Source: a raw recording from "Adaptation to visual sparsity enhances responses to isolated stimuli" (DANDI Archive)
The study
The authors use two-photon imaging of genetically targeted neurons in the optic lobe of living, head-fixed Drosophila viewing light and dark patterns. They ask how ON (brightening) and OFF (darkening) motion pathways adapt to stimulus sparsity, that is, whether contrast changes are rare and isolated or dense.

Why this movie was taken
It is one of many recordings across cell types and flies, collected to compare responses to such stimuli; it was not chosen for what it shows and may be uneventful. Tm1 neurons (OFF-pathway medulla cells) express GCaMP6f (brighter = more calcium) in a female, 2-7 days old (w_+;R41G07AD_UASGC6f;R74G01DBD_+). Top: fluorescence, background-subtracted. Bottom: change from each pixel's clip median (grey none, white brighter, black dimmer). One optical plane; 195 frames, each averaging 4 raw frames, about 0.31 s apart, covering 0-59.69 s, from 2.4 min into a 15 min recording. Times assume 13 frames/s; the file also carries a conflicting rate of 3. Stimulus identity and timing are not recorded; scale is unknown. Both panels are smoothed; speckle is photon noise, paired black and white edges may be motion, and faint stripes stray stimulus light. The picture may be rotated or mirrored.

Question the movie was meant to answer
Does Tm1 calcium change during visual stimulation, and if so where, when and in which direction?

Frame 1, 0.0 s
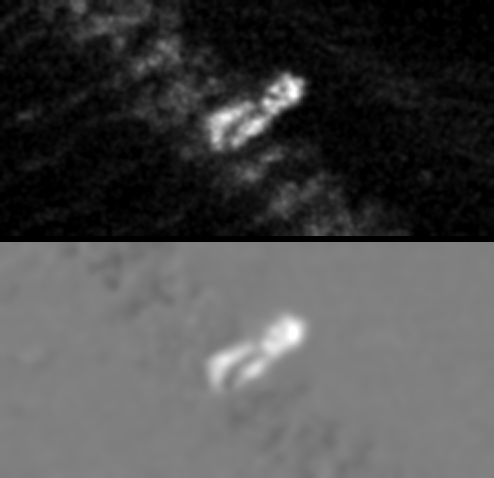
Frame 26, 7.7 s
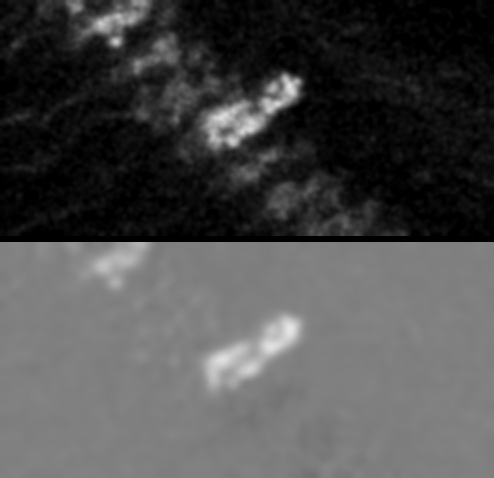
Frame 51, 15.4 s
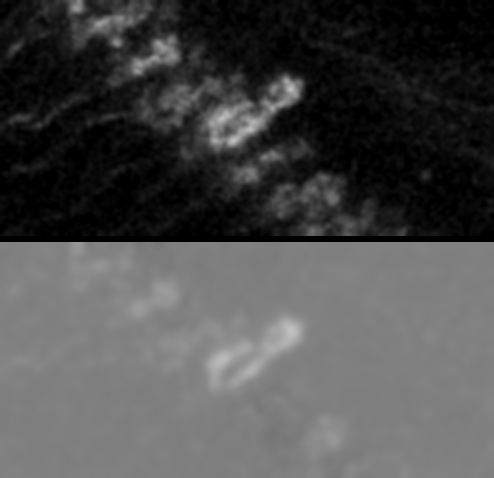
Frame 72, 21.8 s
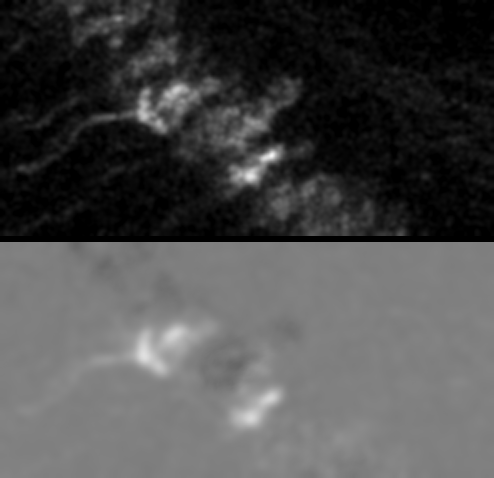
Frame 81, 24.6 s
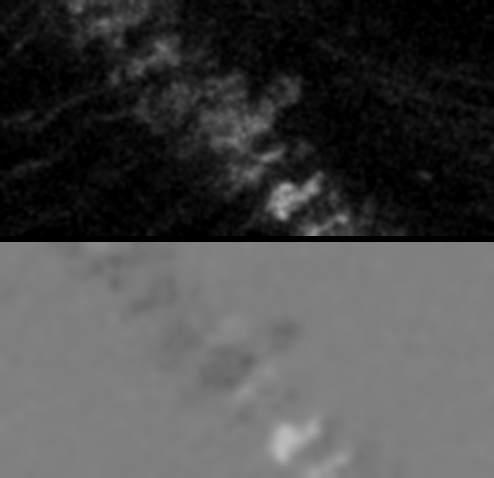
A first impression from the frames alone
The central tuft moves opposite to most of the band, not to one neighbour. Seen: the rest of the band is mostly low during the plateau and rises at 15.1 s when the central column falls. Flanks on both sides fire at 21.8 s once it is quiet. Later the tuft is low at 40.0, 47.7 and 52.6 s while others fire, rises at 56.0 s with the others quiet, and falls at 56.3 s as both sides fire. Inference: opposite stimulus drive on its patch, wide-field inhibition or gain control, or a cell of opposite polarity. Against simple inhibition, the tuft also stays low at 42.5-44.3 s when the band is nearly quiet.

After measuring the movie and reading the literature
One fly visual cell dims when neighbours brighten
In one minute of recording from a fly's visual brain, one cell, bright for the first 20 seconds, dimmed at 19 of 25 moments when the six surrounding columns together brightened, while each of those six columns mostly rose with the others.

What cannot be settled comes first: the stimulus is unrecorded, the cell is unidentified, and only one of 15 minutes is available, so the cause is untested. The opposition is also not constant: it is absent at 34-46 s, when the cell is dimmest.

What is seen is one cell moving against its surroundings. The first reader described the central tuft; pixel correlation narrows this to a rounded bulb, a neck and a forked rim, negative inside a positive band. At 25 peaks of the six flanking columns the bulb lay below its local level 19 times, 7 of 8 before 20 s and 12 of 17 after. The same test on each flanking column gave only 5-9 of 25-29.

The bulb was bright for 20 s and then fell, which alone could create a spurious anticorrelation. After removing slow drift the opposition remains: r=-0.50 overall, -0.75 at 0-19 s, -0.72 at 20-34 s and -0.66 at 46-60 s. At 23-46 s it is borderline, and without drift removal 23-60 s is not significant. Both sides of the band take part during the plateau, the farthest upper-left column least. The reader's named frames hold for the bulb, including the low state at 42.5-44.3 s with quiet flanks; the whole-tuft average does not show the fall at 56.3 s.

Artefact is unlikely but not excluded. Regressing out background and lateral shift weakens but keeps the sign, and the bulb holds its fine pattern at the 15 s dip. Averaging four frames hides order within 0.31 s. Axial motion remains possible.

Two causes are about level, at 40% each. A distinct or atypical neuron sharing the column fits the hollow, bulb-ended outline, the long activity compared with the six columns and core pixels that follow the neighbours, though bleed-through may explain the last and long runs occur elsewhere. An ordinary Tm1 with opposite local contrast or surround suppression fits the loss of effect when the cell is dim and published inhibition onto Tm1. An unhealthy neuron takes 13%, artefact 7%.

It appeared in none of five other movies, two of them Tm1, under possibly different stimuli. The source abstract reports population responses only. The nearest paper opened finds cell-to-cell variability in Tm9 and calls Tm1 uniform. What is left as new is one cell in one fly: a lead, best tested with the full recording, the stimulus log and single-cell labelling.

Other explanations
(1) Ordinary Tm1 receiving opposite local contrast, or suppressed through its receptive-field surround, about 40%. For: center-surround inhibition and C2 contacts onto Tm1 are in print; opposition is strongest when the cell is bright and gone at its floor; weakest with the farthest upper-left column. Against: none of the six columns here and no cluster in two other Tm1 movies shows it; a 20 s plateau is unlike these columns' brief events. Stimulus unknown, so static darkness on this patch is possible. Not testable here.
(2) Unhealthy or over-loaded neuron held depolarised so that normal inhibition becomes visible, about 13%. For: plateau about 1,500 units at the bulb, above neighbours' usual level. Against: it falls to about 130 and rises again at 55-60 s.
(3) Axial motion, stray light, subtraction or bleed-through, about 7%. For: columns and background share a common mode of about r=0.5; background rises 9% at flank peaks; regression weakens the whole-clip r from -0.50 to -0.34. Bulb pattern match falls to 0.82 when it is dim at 140-150, expected from noise but not proof. Against: sign survives regression, pattern 0.98 at the 15 s dip, cell-shaped outline.
Not enough alone: the slow plateau (opposition survives drift removal at 20-34 and 46-60 s); simple inhibition by active flanks (cell low at 42.5-44.3 s with quiet flanks).

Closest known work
Nearest: PMC10882054 (passages read). Cell-to-cell variability within a Tm type, in Tm9; states Tm1 receptive-field widths and kinetics are similar across columns and flies. Same: variable columnar OFF neurons. Differs: no cell opposing its neighbours; makes an atypical Tm1 less expected.
PMC8371135 (passages read): Tm1, Tm2, Tm4 and Tm9 respond positively to OFF bars; Tm1 does not respond to ON, Tm2 and Tm9 respond negatively. Differs: averages with known stimuli.
PMC13211874 (passages read): C2 contacts Tm1 and may set up center-surround inhibition. Same: possible mechanism. Differs: no simultaneous column-against-column activity in the passages.
PMC6845231 (passages read): opposite-polarity calcium in L1 vs Mi1/Tm3 in the same layers; GluClα expressed in Tm1. Differs: other types, stimulus-locked.
Left as new: only the single cell seen here, bright for 20 s and opposing six flanking columns in one movie.

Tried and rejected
Whole-tuft ROI: mixes signals, hides the effect after 23 s, and at flank peaks shows only 0.97 of local level (p=0.06). Raw clip-wide tuft correlation: -0.43, within its null of -0.47 to 0.51. 'Persists in every epoch': rejected, absent at 34-46 s. Regression on six columns for one causal neighbour: weights differ between epochs, none stable. Motion, background and saturation as full explanations. Literature searches; two last refused. Full 15 min and stimulus log unavailable.

